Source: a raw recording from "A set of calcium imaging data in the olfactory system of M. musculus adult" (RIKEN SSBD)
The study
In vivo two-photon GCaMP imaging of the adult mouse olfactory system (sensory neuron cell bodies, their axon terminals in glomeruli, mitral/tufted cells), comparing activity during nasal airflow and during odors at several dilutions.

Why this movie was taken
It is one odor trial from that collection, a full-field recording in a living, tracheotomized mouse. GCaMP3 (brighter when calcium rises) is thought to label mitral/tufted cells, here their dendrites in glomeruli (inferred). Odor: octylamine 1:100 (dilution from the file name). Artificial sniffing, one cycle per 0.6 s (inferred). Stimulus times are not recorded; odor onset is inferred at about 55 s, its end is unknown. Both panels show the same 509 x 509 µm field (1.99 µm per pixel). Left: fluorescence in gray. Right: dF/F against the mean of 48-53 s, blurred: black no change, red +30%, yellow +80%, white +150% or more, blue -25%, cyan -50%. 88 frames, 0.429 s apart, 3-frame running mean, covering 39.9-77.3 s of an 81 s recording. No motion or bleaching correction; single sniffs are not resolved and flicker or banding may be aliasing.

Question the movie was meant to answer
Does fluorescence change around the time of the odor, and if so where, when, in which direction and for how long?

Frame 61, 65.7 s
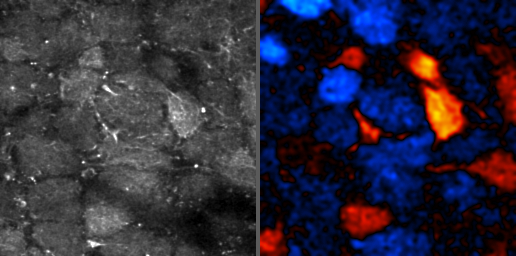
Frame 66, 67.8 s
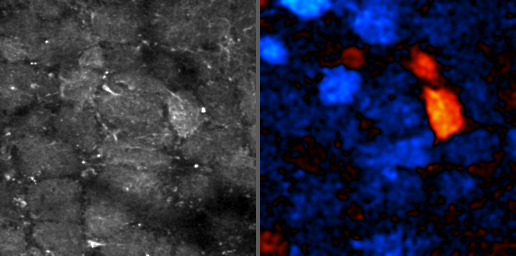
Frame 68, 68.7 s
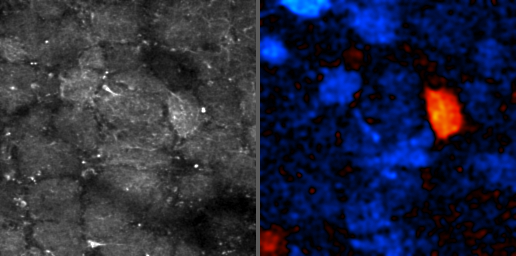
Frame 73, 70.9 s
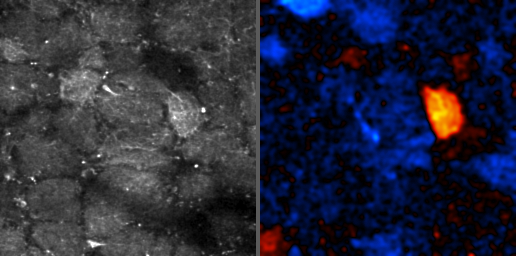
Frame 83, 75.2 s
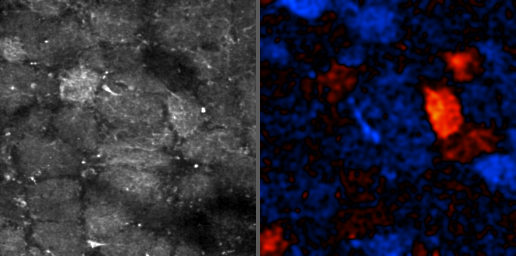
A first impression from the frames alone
A glomerulus outlasts the collapse of its neighbours by about 10 s and rises again. Seen: it stays near 43% when others collapse at 66.6-68.7 s, climbs to about 57% near 69.6-70.9 s, fades to about 33% and rises again to about 47% at 77.3 s. Known: indicator clearance alone cannot produce a rise. Inference: residual octylamine on high-affinity receptors, recurrent excitation between coupled tufts, or release from inhibition as neighbours stop could each sustain it. The first rise follows the offset collapse, which fits disinhibition. Short flickers are suspect because aliased sniffing would give a period of about 1.5 s.

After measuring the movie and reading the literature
One smell module stays active after odor ends
In three of three trials of one field of view, one glomerulus in a mouse's olfactory bulb stayed bright until the movie ended, about 9 seconds after its neighbours switched off; why is untested, though a breathing-like rhythm in it suggests it is still being driven with each artificial sniff.

One glomerulus outlasts its neighbours in 3 of 3 trials. The claimed second rise holds as a positive slope in only 1 of 3. The cause is untested: no odor or sniff trace, clean-air trial, dilution series or terminal imaging exists here.

What is seen. Neighbours reach half of their fall at 67.3-68.0 s. This glomerulus averages 51, 54 and 47% above baseline from 70 to 77 s, when the movie ends. Among 15 segmented excited regions, only it and, weakly, one corner glomerulus remain above 10% in every trial. Drift is at most 0.2 pixel. The 3-frame averaging blurs by under half a second and cannot make a 9 s signal. Indicator clearance cannot either, since neighbours clear in about 1.5 s.

The first 're-rise' is mostly a pause. Slopes go from -4 to -7 %/s before offset to +3.4, -1.4 and -0.4 at 67-71 s, then fall again. A short-window step is positive in all trials and beats its own baseline in two, but includes the flicker described next. The last-frame upturn has the flicker's timing but is too large for it in two trials, so it stays unresolved.

The flicker is informative. Sniffs every 0.6 s, sampled every 0.43 s, should look like 0.66 Hz. The glomerulus has that rhythm during odor and after offset in 3 of 3 trials, beyond smoothed noise, and not before odor. Its trial-to-trial phase shifts resemble those of other glomeruli. This suggests sniff-paced drive outlasting the main odor response.

Residual octylamine on sensitive receptors is my best explanation, at about 50%. A late rise fits. Several measurements go against it. The rhythm grows while the mean falls, and its phase is unsteady just after offset. Other regions show the rhythm in clean air before odor, so it need not mean odor is present. A late neighbour shuts off promptly. Local excitation paced by airflow (about 28%) and disinhibition (about 12%) remain open.

The nearest paper I opened, PMC8059884, already reports glutamate signals onto mitral/tufted dendrites that return slowly after odor offset. What is left is one well-repeated example in one field, with a pause as neighbours stop. The source paper and figure S4 were not accessible, and two likely closer papers on odor afterimages and persistent discharge could not be opened. Stopping the sniffs just after offset, with odor measured at the nostril and terminals imaged above 10 Hz, would decide: sniff-delivered odor predicts that the signal ends with the sniffs; self-sustained activity predicts that it does not.

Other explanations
1. Persistent local excitation in G, paced by clean airflow, without residual odor: about 28%. For: other regions follow airflow without odor and G's rhythm grows as its mean falls. Against: G showed no rhythm above noise before odor.
2. Disinhibition as main cause: about 12%. For: decay pauses in 3/3 as neighbours collapse, and the rhythm grows. Against: G was already high, and the fitted slope is not positive in 2/3.
3. Slow shut-off in the receptor neurons themselves: about 8%. Needs terminal imaging.
4. Indicator clearance alone: about 1%. Neighbours with the same indicator clear in about 1.5 s.
5. Motion, focus, averaging or display as cause of the persistence: about 1%.
6. Sampling alias, for flickers only: about 85% for the 1.5 s flicker; about 50% for the final upturn, too large in 2/3 trials. The sniff period itself is inferred, not recorded.

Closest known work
Nearest opened: PMC8059884. Glutamate onto mitral/tufted dendrites in mice includes 'prolonged increases that returned slowly to baseline after odorant offset', differing by glomerulus, with highly correlated calcium. Same: glomerulus-specific slow return, inhalation-linked input. What is left as new: the octylamine case, 9 s or more after a 12 s response, a decay that pauses when neighbours collapse, and sniff pacing that appears with odor and stays.
PMC13066794 (opened): mitral/tufted glomerular calcium carries odor information through the interval after odor. Differs: stresses OFF patterns anticorrelated with ON; G stays excited.
PMC3578271 (opened): OFF responses in juxtaglomerular neurons. Differs: G is ON-sustained.
PMC7073388 (opened): amine-responsive glomeruli, GCaMP3, respiration-locked fluctuations in postsynaptic cells with and without odor. Differs: no long outlasting in passages read.
PMC6768483 (opened): post-odor and airflow responses in some lateral-bulb glomeruli.
PMC9352350 (opened): amines activate putative amine-receptor glomeruli; spatial only.
PMC5719977 (opened): background-odor history; nothing matching found.
PMC3761593 (tried, unavailable) and Matsumoto 2009, 'Odor-induced persistent discharge of mitral cells' (not opened): titles from a reference list; leads, possibly the closest.

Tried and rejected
- Net re-rise as a general property: positive fitted slope in 1/3 trials; flat or falling in the 3-s average in 2/3. My short-window contrast was more favourable (positive 3/3, above own baseline maximum 2/3; trial mean +7.3 against a baseline maximum of 2.2), but it includes the alias. My first draft said only the main trial exceeded its baseline maximum; trial 2 does too (+5.4 against 4.4).
- The rhythm as smoothed noise: rejected by surrogates in 3/3 during and after odor, while pre-odor is within noise. White noise was assumed.
- Continuous phase through offset: not found.
- Color-map decoding in a check used a wrong ramp and saturated; not used.
- Motion, duplicates, saturation: rejected for the persistence. Spill: side edges stay near -10 to +5%; the strip below reaches +10-23% after offset, too little to explain G.
- Averaging: the movie's 3-frame mean blurs offset by about 0.4 s and cuts a 0.66 Hz signal to 19%; it cannot make a 9 s signal. My 3-s mean also blurs the pause, but the slope fits on the supplied frames show it too.
- Excerpt: the movie stops at 77.3 s of 81 s, so the end of the response is unseen.

